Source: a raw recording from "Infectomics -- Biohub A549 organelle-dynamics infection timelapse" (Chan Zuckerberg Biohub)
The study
Live A549 human lung adenocarcinoma cells carrying fluorescent reporters are imaged in 3D over time on Mantis, a combined label-free and light-sheet microscope. With this marker the archive holds 30 fields with Zika virus at MOI 5 (five wells) and 6 uninfected control fields (one well). Fields of one well can overlap, so they are not independent replicates.

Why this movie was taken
It is one Zika virus, MOI 5 field of that collection, not chosen for what it shows, and it may be uneventful. Left panel: fluorescence, green = G3BP1 (cytosolic; gathers in stress granules), magenta = pAL17 (viral infection reporter). From general knowledge, not the record, sensors of this kind are anchored in the endoplasmic reticulum and move into the nucleus once the viral protease cuts them. Right panel: label-free phase of the same field, one plane. 55 frames, 30 min apart, from 3 to 30 h after infection, if the archive's 'hours post perturbation' marks the first frame; 0.227 µm per pixel. Fluorescence is a projection that may not span the cells' whole depth, at gamma 0.7 and fixed contrast; bright parts can saturate. Bleaching, drift and focus are uncorrected. Machine-predicted channels are not shown.

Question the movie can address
Do the distributions of the infection reporter and G3BP1, and the cells' appearance in phase, change over time, and if so when and in which cells?

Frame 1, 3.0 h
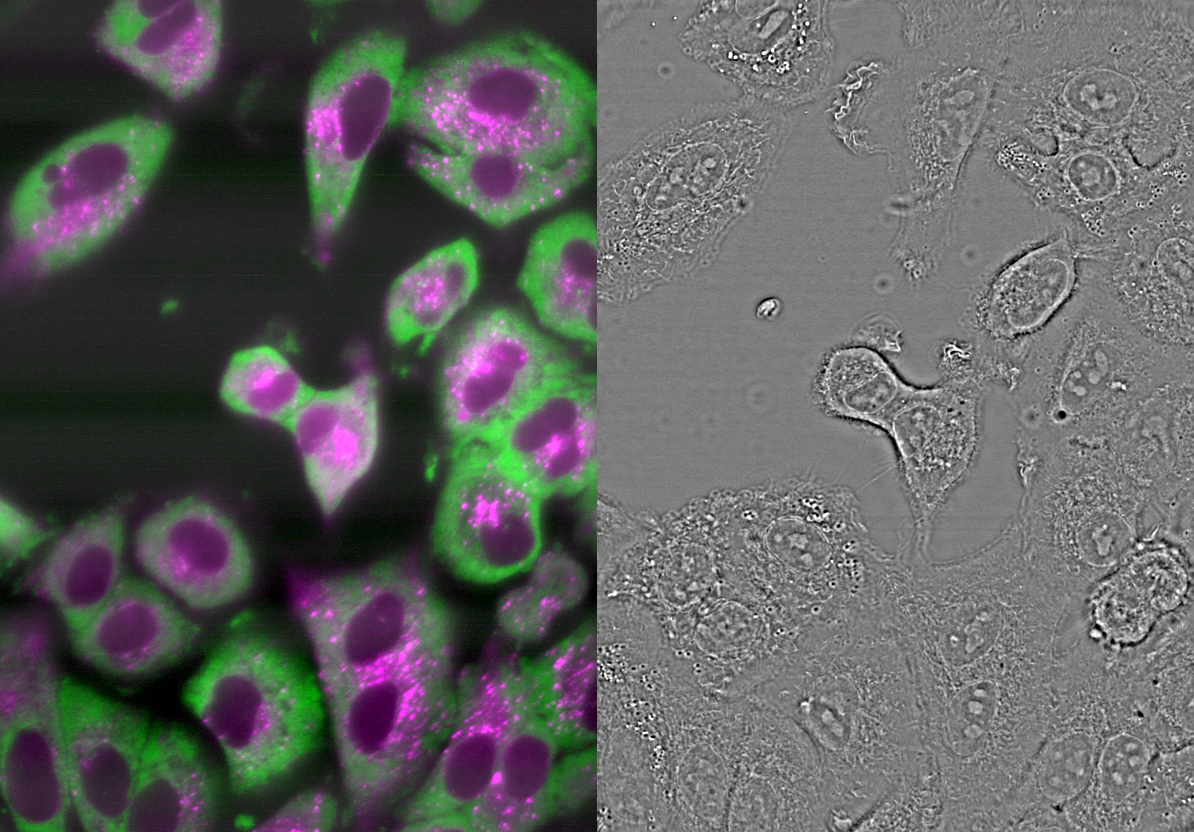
These A549 lung epithelial cells have been exposed to Zika virus, whose RNA genome is translated at the ER into one polyprotein that the viral NS2B-NS3 protease helps cut apart. The pAL17 reporter, if it works like similar sensors, stays tethered to the ER until that protease releases it to the nucleus, so nuclear gain would mark cells making viral protein. G3BP1 reports another response: when stress kinases such as PKR stall translation, it condenses with untranslated mRNA into stress granules, although in other studies Zika often suppresses this (PMC6613768).

At 3 h most cells look to be before detectable viral protease activity. pAL17 lies mainly in the cytoplasm, concentrated beside the nucleus and in bright puncta, probably reporter held in Golgi, endosomes or lysosomes, while most nuclei are dimmer. The two joined cells in the open gap have somewhat brighter nuclei, but they are compact, so overlying cytoplasm could contribute; this is not yet evidence of cleavage. G3BP1 is diffuse through the cytosol and excluded from nuclei, without clear granules, so translation shows no sign of a granule-forming arrest. In phase most cells are spread, with intact nuclear outlines and nucleoli. One cell on the right is rounded and two-lobed with a waist, most likely in cytokinesis; its weak G3BP1 probably means that the rounded cell rises beyond the projected depth.

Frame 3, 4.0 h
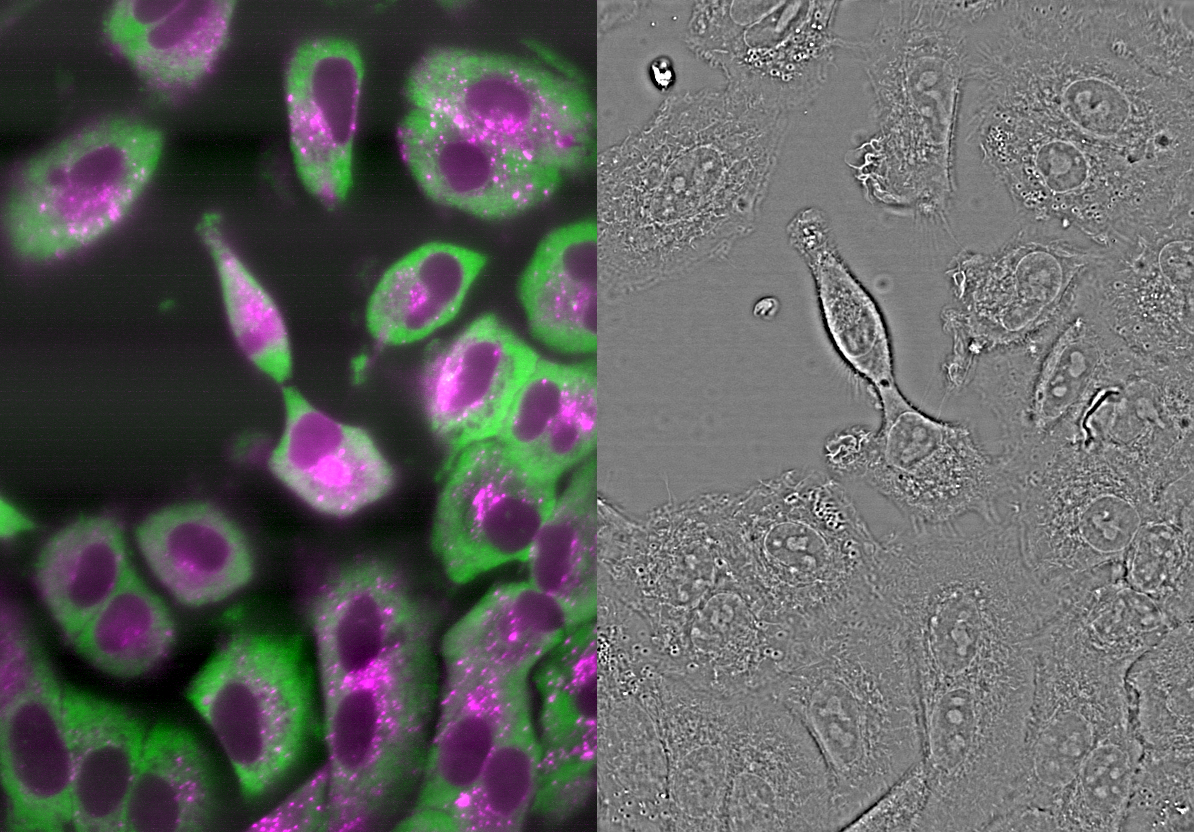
The rounded cell among the lower-right neighbours completes division: its two lobes become two adjacent daughters by 3.5 h, and by 4 h both have distinct nuclei and are flattening back onto the substrate. This cell, at least, could divide despite exposure to virus; its infection status is unknown.

The joined pair in the gap is pulling apart. The upper cell stretches into open space behind a rough, probably ruffling, front while its partner spreads the opposite way, leaving a thin tether. They could be sisters with a persistent midbody bridge or simply adherent cells under traction; their earlier division was not seen.

As the lower partner flattens, its pAL17 remains strongest beside the nucleus, which is not clearly gaining signal, so overlying cytoplasm or high expression still explains it better than cleavage. Elsewhere nuclei stay dimmer than the perinuclear reporter, and G3BP1 remains diffuse: no detectable protease or stress-granule response yet.

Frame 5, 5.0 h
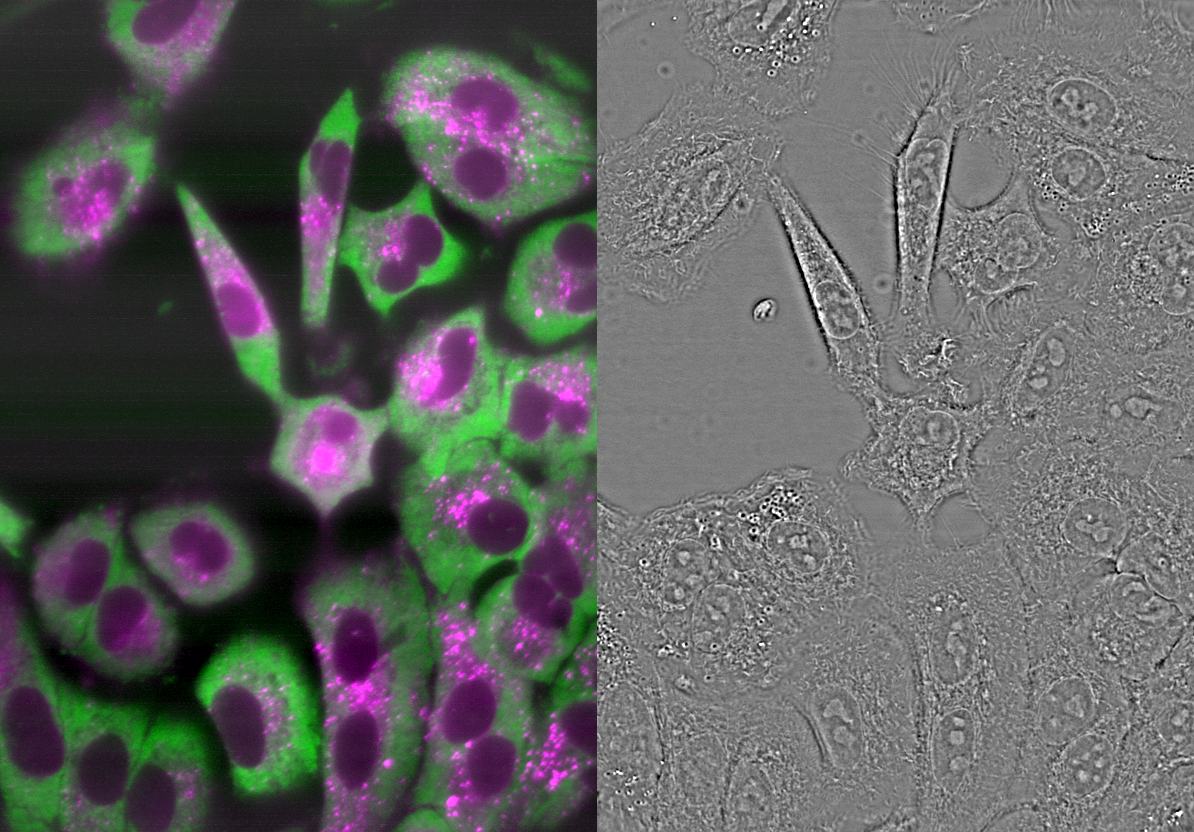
The cells bordering the gap are remodelling their adhesions and migrating, while neither reporter yet shows a viral or stress response. The joined pair lost its tether by 4.5 h, but by 5 h the upper cell's broadened rear meets its partner again. They can therefore part and re-touch, which makes a lasting midbody bridge less likely, though it does not rule out that they are sisters. The partner has drawn itself into a many-cornered shape, also touching its neighbour.

The cell at the top of the gap first spread into a triangle, then became a long spindle advancing toward the pair. Its ruffling front leads, and fine retraction fibres at the rear suggest adhesions left behind, as expected of actin-driven crawling.

pAL17 remains strongest beside the nucleus in the bright partner, whose nucleus is now distinctly dimmer than that pool. This favours uncleaved, highly expressed reporter. G3BP1 stays diffuse, even in the cells changing shape most, so their remodelling is not accompanied by stress granules.

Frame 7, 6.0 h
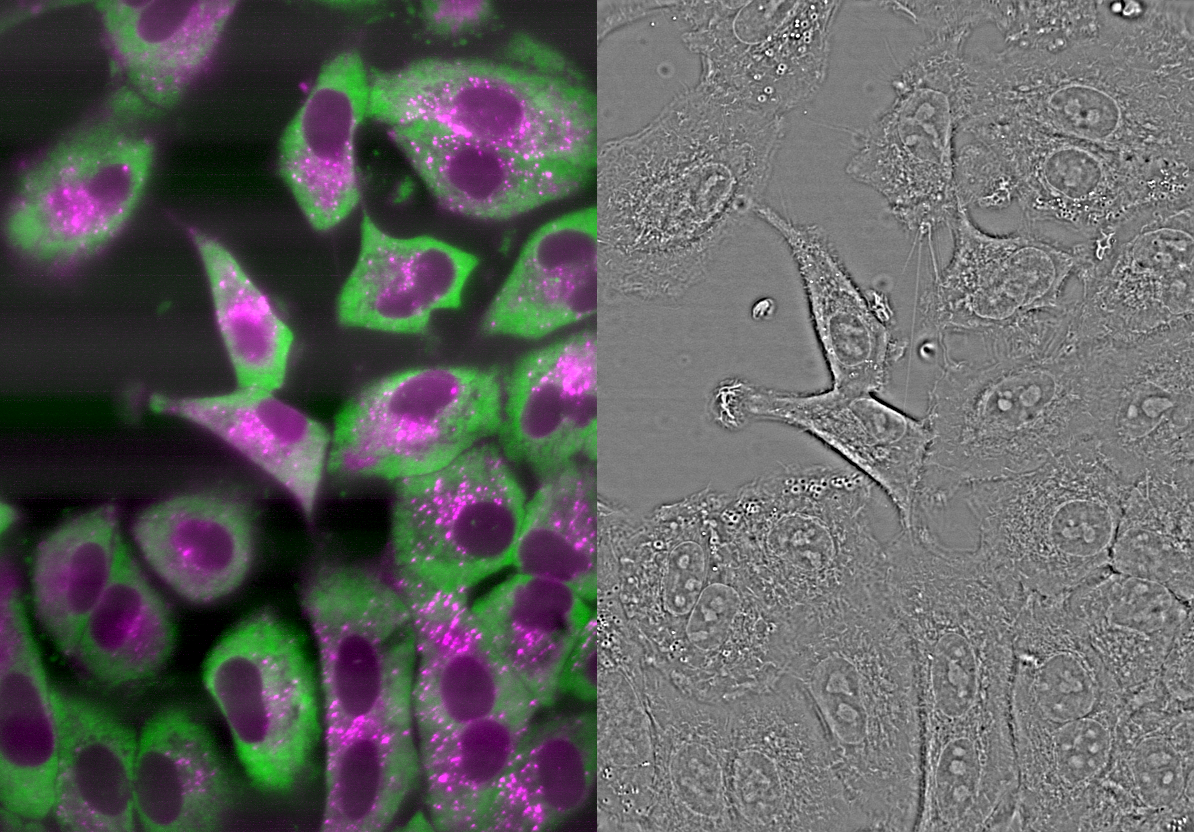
The cells around the gap are reversing direction, consistent with actin protrusion at one end and myosin-driven contraction at the other rather than steady migration. The spindle cell stretched further by 5.5 h while holding a contact with its large neighbour. By 6 h it had pulled back its lower end and broadened near that neighbour, leaving fine retraction fibres where the end had been. I read its advance toward the pair as directed crawling, but it was short-lived.

The bright partner rounded up at 5.5 h with a ruffle at its edge, then sent a ruffle-tipped protrusion into open space by 6 h, still touching the upper cell. Its compact pAL17 pool spread into puncta beside a dimmer nucleus, probably because Golgi or endosomal membranes rearranged as the cell flattened. The upper cell shortened, and its brighter nuclear region overlaps a perinuclear pool, so cleavage remains unproven there. Elsewhere nuclei stay dim, and G3BP1 stays diffuse: still no clear protease or stress-granule response.

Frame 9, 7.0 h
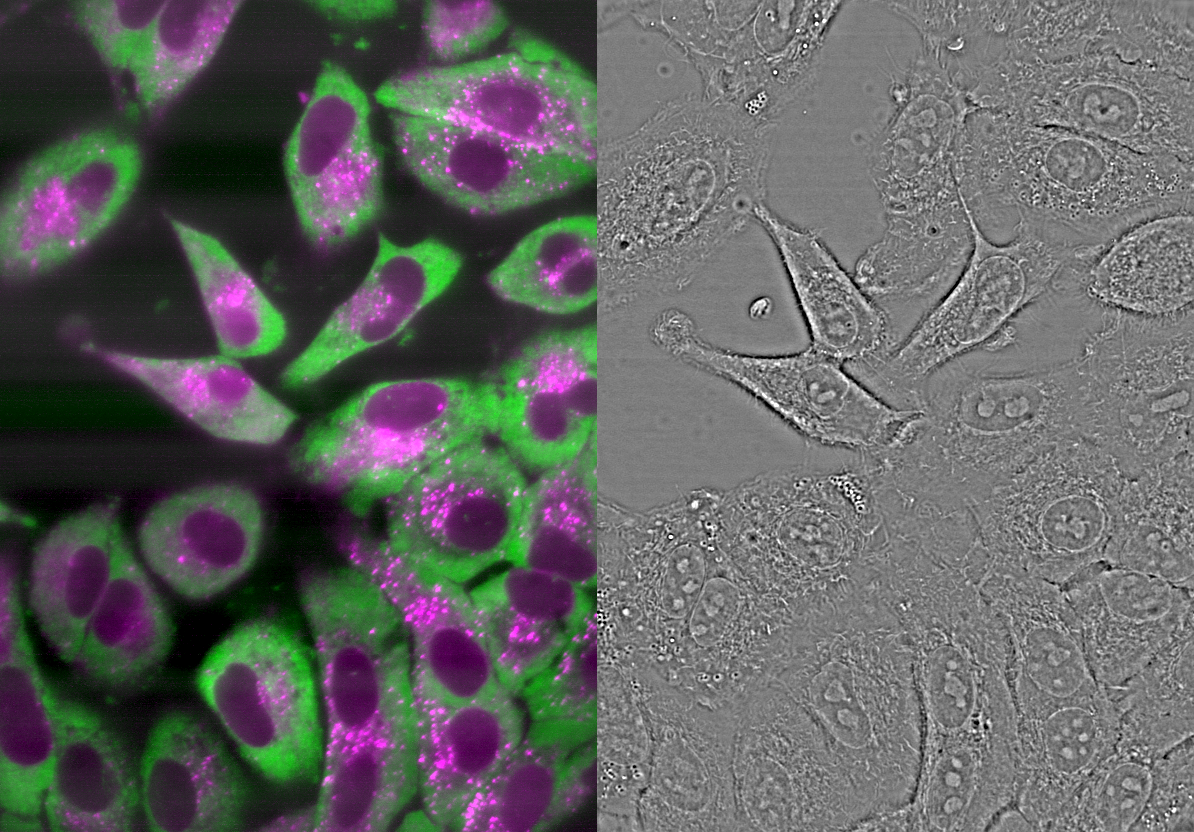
The gap-bordering cells keep cycling between protrusion and contraction, still without a clear viral or stress response. The bright partner withdrew its leftward arm and became a compact, ruffled cell at 6.5 h, then re-extended a ruffle-tipped arm in much the same direction by 7 h. With its rounding at 5.5 h, this suggests repeated actin-driven advance and myosin-driven collapse, though half-hour sampling cannot give a period. Its many-cornered neighbour stretched into a spindle, its lobed nucleus lengthening with it, probably under cytoskeletal tension. The cell at the top of the gap now spreads a thin lamella toward the pair, resuming its advance.

The large neighbour beside that cell now shows a border between its two nuclei, so it is more likely two overlapping cells than the single cell I described. A cell at the right edge has contracted and thickened, still with a visible nucleus; early mitotic rounding is possible.

pAL17 remains strongest in perinuclear pools and puncta, with no sustained nuclear gain, and G3BP1 stays diffuse even in contracting cells.

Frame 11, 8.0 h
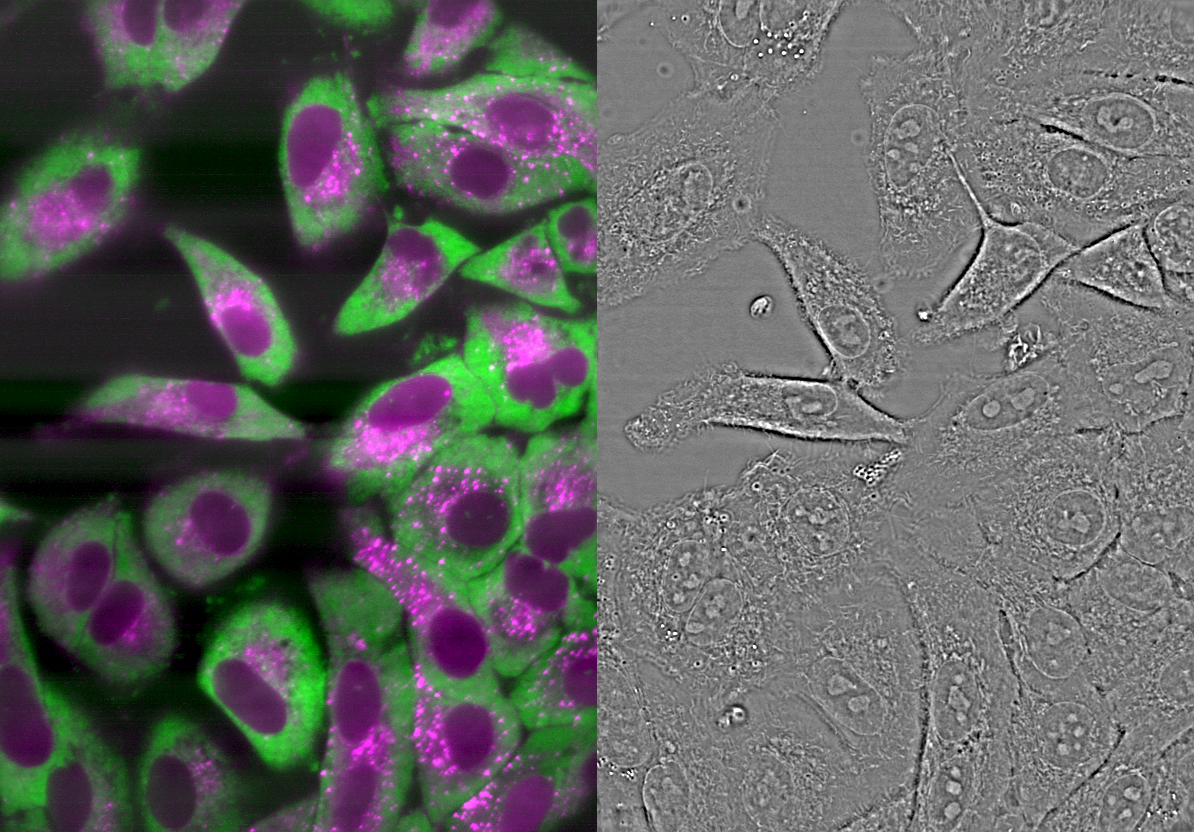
The cell at the right edge has entered cell division, confirming the early mitotic rounding I suggested at 7 h. Its nucleus was still distinct then. By 7.5 h it was a tightly rounded, two-lobed cell in cytokinesis, and by 8 h two daughters were spreading side by side, one already triangular and touching the spindle-shaped neighbour. Mitosis therefore continues in the exposed culture, though this cell's infection status is unknown and final separation of the daughters cannot be seen. The lobes' weak G3BP1 at 7.5 h probably reflects a rounded cell extending beyond the projected depth, since its daughters are bright again, with G3BP1 excluded from their nuclei.

The bright partner repeats its cycle: its arm collapsed by 7.5 h and re-extended as a broad, ruffled protrusion by 8 h. The spindle neighbour shortened, its nucleus bending around the perinuclear pAL17 pool at 7.5 h before partly relaxing, consistent with contractile forces deforming it.

The upper cell's nucleus is now better separated from its perinuclear pool and remains brighter than most, but it shows no clear gain. Nuclear pAL17 edges up by about 15% between 7 and 8 h in the cell at the top of the gap and in a G3BP1-rich cell of the lower monolayer, too little to separate from flattening. Elsewhere, pAL17 remains perinuclear and punctate, and G3BP1 is diffuse: still no convincing protease or stress-granule response.

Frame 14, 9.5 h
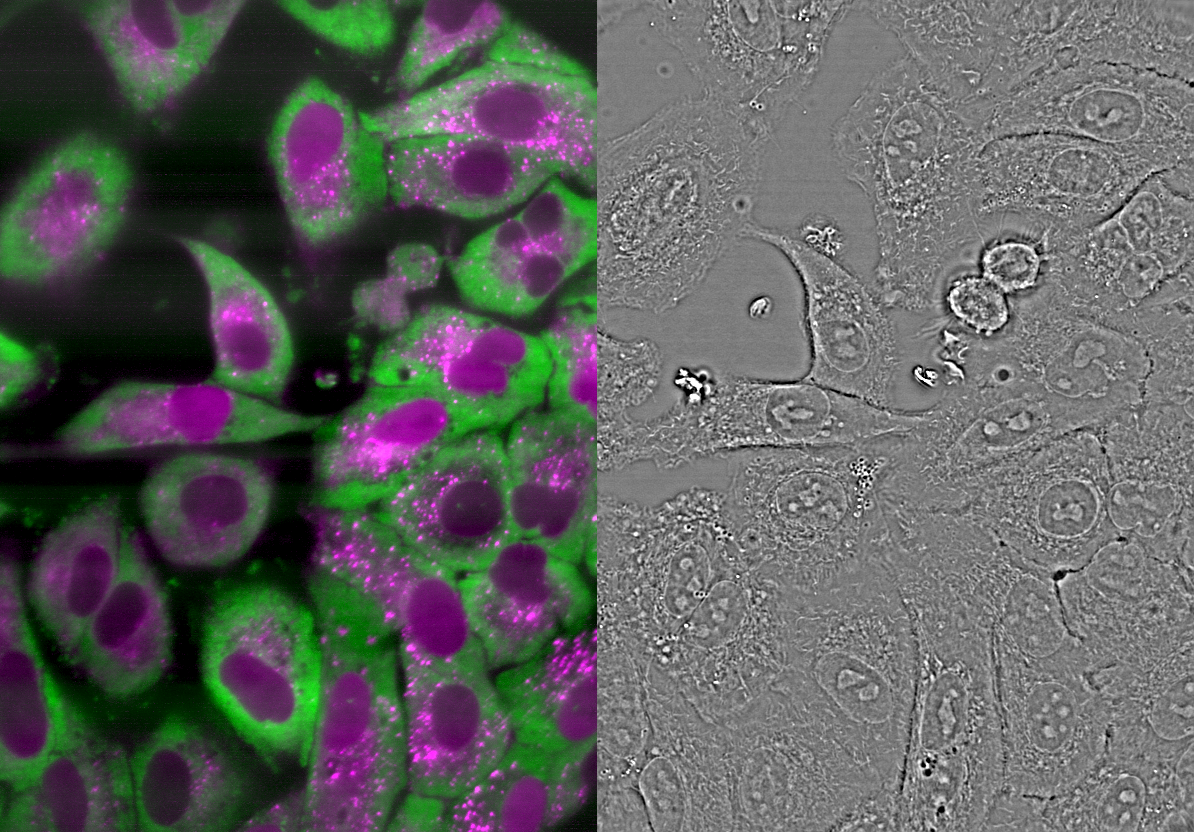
The first convincing hint of viral protease activity may now be appearing in a subset of cells. In the ruffle-tipped cell at the lower edge of the gap, the nucleus comes to outshine its fading perinuclear pool, from about 1.5 times as bright at 8.5 h to about 3 times by 9.5 h. Cleaved reporter entering the nucleus would do this, although a light-sheet shadow crossed this cell at 8 h and flattening or loss of the cytoplasmic pool could contribute. The cell at the top of the gap and two cells at its right border also gain nuclear signal, as do, more weakly, the G3BP1-rich lower cell and one cell of the right-hand monolayer. Many neighbours keep dim nuclei, which argues against a field-wide brightness change, but persistence is needed to call infection.

The spindle-shaped neighbour was entering mitosis. By 9 h it has contracted and its pAL17 puncta lie across a no longer distinct nucleus, consistent with envelope breakdown; by 9.5 h two round daughters adjoin. The right-edge daughters have come back together, with no clear border between several nuclear profiles, as if cytokinesis had failed.

G3BP1 remains diffuse, including in the candidate cells, so any protease activity is not accompanied by visible stress granules.

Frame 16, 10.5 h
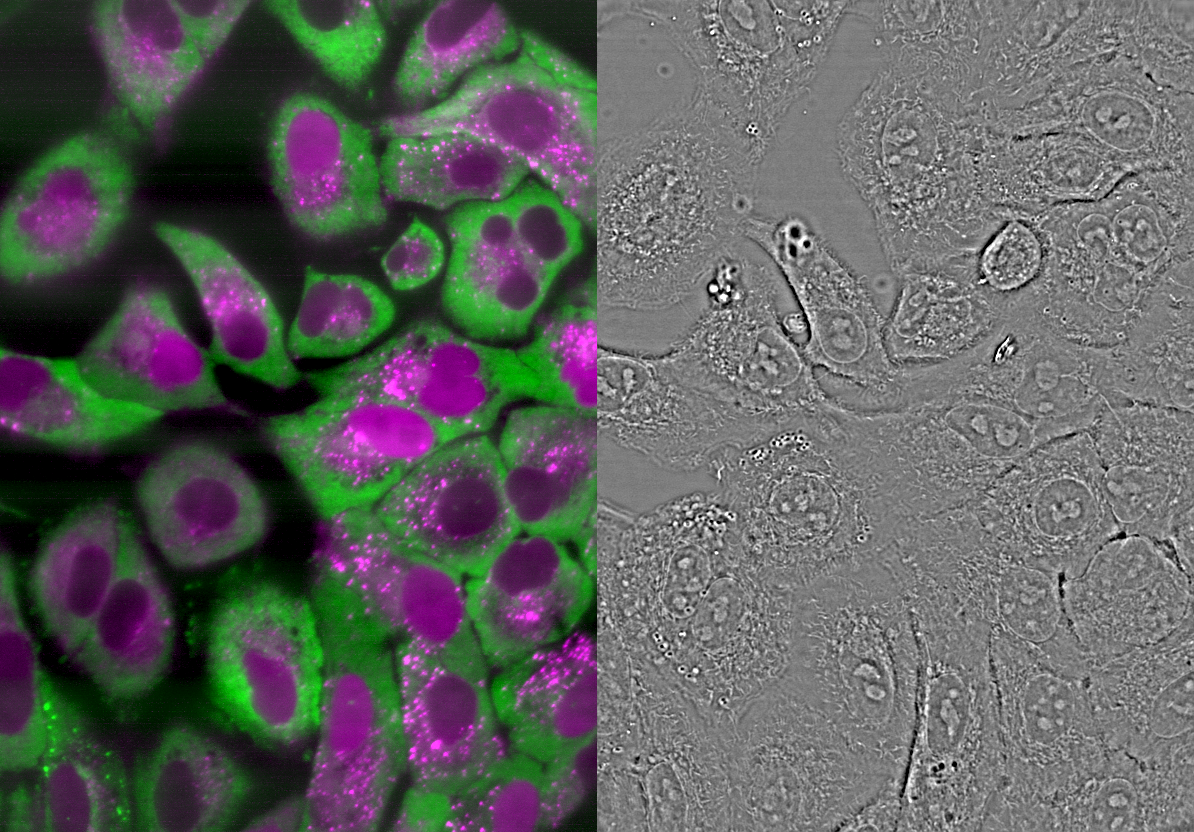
The nuclear pAL17 gain now persists in several cells, strengthening the case for protease activity there. The ruffle-tipped cell keeps a nucleus brighter than its diffuse perinuclear pool even as it shortens from a tailed spindle to a triangle, so changing shape alone explains it less well. The two cells at the gap's right border and the cell at its top also retain bright nuclei, and the G3BP1-rich lower cell and a cell of the right-hand monolayer now reach more than twice the brightness of their adjacent cytoplasm, while many neighbours stay dim.

By 10.5 h a lower-left cell shows several G3BP1 puncta that were not evident before. These are the first candidate stress granules, but with one frame and no striking nuclear pAL17, neither their identity nor a link to infection is established.

The daughters of the spindle-shaped cell spread by 10 h with G3BP1-free nuclei, though one rounds again by 10.5 h. The right-edge cell still holds three nuclear profiles within one continuous G3BP1 outline and no border shows between them in phase, so its cleavage furrow probably regressed and left one multinucleated cell; tight overlap is now less likely.

